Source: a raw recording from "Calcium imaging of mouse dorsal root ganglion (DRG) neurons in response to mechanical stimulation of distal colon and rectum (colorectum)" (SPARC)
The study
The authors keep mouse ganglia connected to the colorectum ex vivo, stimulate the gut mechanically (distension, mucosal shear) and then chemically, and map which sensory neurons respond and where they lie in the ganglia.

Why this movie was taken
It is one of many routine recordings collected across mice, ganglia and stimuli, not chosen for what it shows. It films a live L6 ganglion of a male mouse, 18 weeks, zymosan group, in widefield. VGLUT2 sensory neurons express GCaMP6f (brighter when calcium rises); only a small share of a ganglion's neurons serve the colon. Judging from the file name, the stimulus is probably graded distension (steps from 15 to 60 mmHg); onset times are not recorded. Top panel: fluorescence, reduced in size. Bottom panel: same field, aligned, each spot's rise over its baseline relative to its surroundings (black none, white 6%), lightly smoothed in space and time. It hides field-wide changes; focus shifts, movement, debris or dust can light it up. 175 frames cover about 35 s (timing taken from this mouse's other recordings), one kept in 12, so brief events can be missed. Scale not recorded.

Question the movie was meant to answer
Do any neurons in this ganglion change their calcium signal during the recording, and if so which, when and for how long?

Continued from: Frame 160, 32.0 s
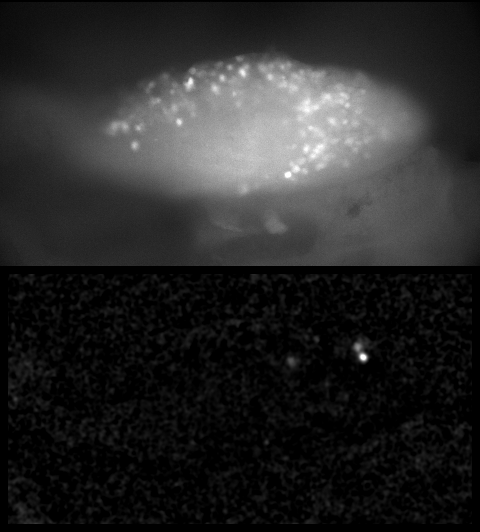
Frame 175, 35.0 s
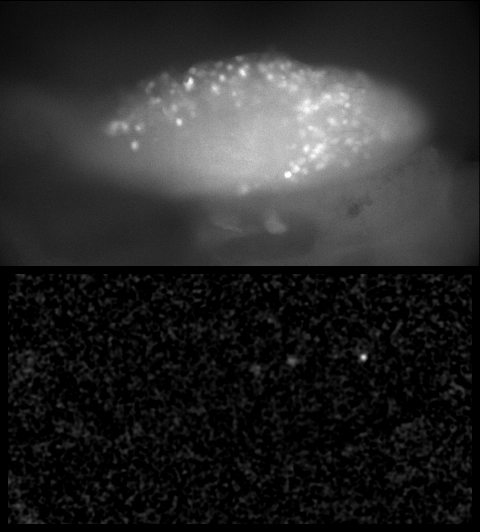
The sustained responder near the upper edge is finally clearing its calcium, and its partner has recovered. The responder holds the map's ceiling until about 34.0 s, then its spot shrinks by 34.6 s and drops just below full scale by 35.0 s, its soma falling from some 17% to 8% above rest. Spiking has probably slowed or stopped, after two long episodes split by the near-recovery at 30.8 s, though the recording ends too soon to exclude another pause. The partner dims by 32.6 s, brightens modestly at 33.0 to 33.4 s, perhaps from a few spikes, and is almost at the mottling by 35.0 s. The stronger mottling in this last frame is probably noise from less smoothing at the recording's end.

The inner-side patch persists at its fixed site in steady light, so a weakly active, out-of-focus neuron is now the likelier reading.

Overall, four neurons respond convincingly: one in three brief bursts, one in two separate episodes of about three and six seconds, and an adjacent pair, one bursting repeatedly since about 8 s and the other firing weakly near 17 s and then for long periods. Most visible somata stay quiet, as expected if only colonic afferents are driven. The first firing follows the field's first darkening, but without a pressure record, and with firing between and after the darker periods, ongoing discharge remains possible.

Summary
Sensory neurons of this L6 ganglion carry signals from the periphery to the spinal cord. Spikes that invade a soma open calcium channels, so GCaMP6f brightens, then dims as calcium is cleared. For about 8 s the visible somata stayed at rest. Then four neurons fired. The lower-border neuron gave brief bursts at 8.4, 20.9 and 30.0 s. A neuron where the crowded edge meets the dense cluster loaded calcium from 8.6 to 11.9 s and again from 18.1 to 24.9 s. Of two adjacent neurons near the upper edge, one gave small transients from 8.2 s on and much larger ones from 21.7 to 26.1 s and 26.6 to 35 s. The other fired weakly near 17 s, then strongly from 23.1 s; it nearly recovered at 30.8 s, rose again and was still raised at 35.0 s. Most somata stayed quiet. The whole field, empty bath included, dimmed by a few percent four times, for about 5 s each. This matches the four five-second pressure steps used in such a preparation (PMC6513768), so the steps are probably visible indirectly. Gut stretch then fits much of the recruitment; ongoing discharge, perhaps promoted by zymosan, could explain the rest.

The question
Yes: four neurons change their calcium convincingly. The lower-border neuron has three transients that rise within 0.2 to 0.4 s, halve in about a second and leave a tail of some 3 s. The edge-cluster neuron has two episodes of about 3 and 6 s, the second with two peaks. The first upper-edge neuron has brief transients near 8.3, 10.8, 14.5, 16.7, 17.6 and 20.3 s, then two long episodes of about 4 and 8 s. Its neighbour has a weak one of about a second near 17 s, then two of about 8 and at least 4 s. An inner-side patch (from 17.3 s, steadier after 26 s) is probably a fifth, out-of-focus neuron; the fringe patch near 8 s remains a candidate because uneven dimming could add to it. The movie answers which, when and how long clearly for these four, but only partly for the ganglion: deep, weak or very brief responses may be missed, the last response is cut off, and the cause is unproven.

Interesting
1. The field dimmed near 7.1-11.8, 13.4-18.2, 19.8-24.8 and 26.2-31.3 s. Nothing fired convincingly before the first dimming, and the first upper-edge neuron fired in all four periods, most strongly in the last. That suits a stretch-sensitive afferent and rising pressure. I am sure of the dimming, which is not neuronal, and fairly confident that it marks the stimulus, since another distension recording of this ganglion shows similar periods and a mucosal shear recording one long period. Test with a recorded valve and pressure trace.

2. Firing and dimming do not match fully. The edge-cluster neuron began its second episode in a gap, the sustained upper-edge neuron rose again after the fourth period, and the lower-border neuron skipped the second. In another distension recording the lower-border neuron fired before the first dimming. Release responses, gut contractions or ongoing discharge might explain this. I am confident of the timing, not the cause. Test with unstimulated recordings, muscle relaxation and silencing of the nerve to the gut.

3. The upper-edge neighbours often diverged although they touch. They could share a gut field, or be linked through satellite glia, whose coupling rises in colonic inflammation (PMC4602093). Their adjacency is firm; coupling is a guess, and opposite trends argue against a strong one. Test with repeated stretches, retrograde tracing from the colon and a gap-junction blocker.

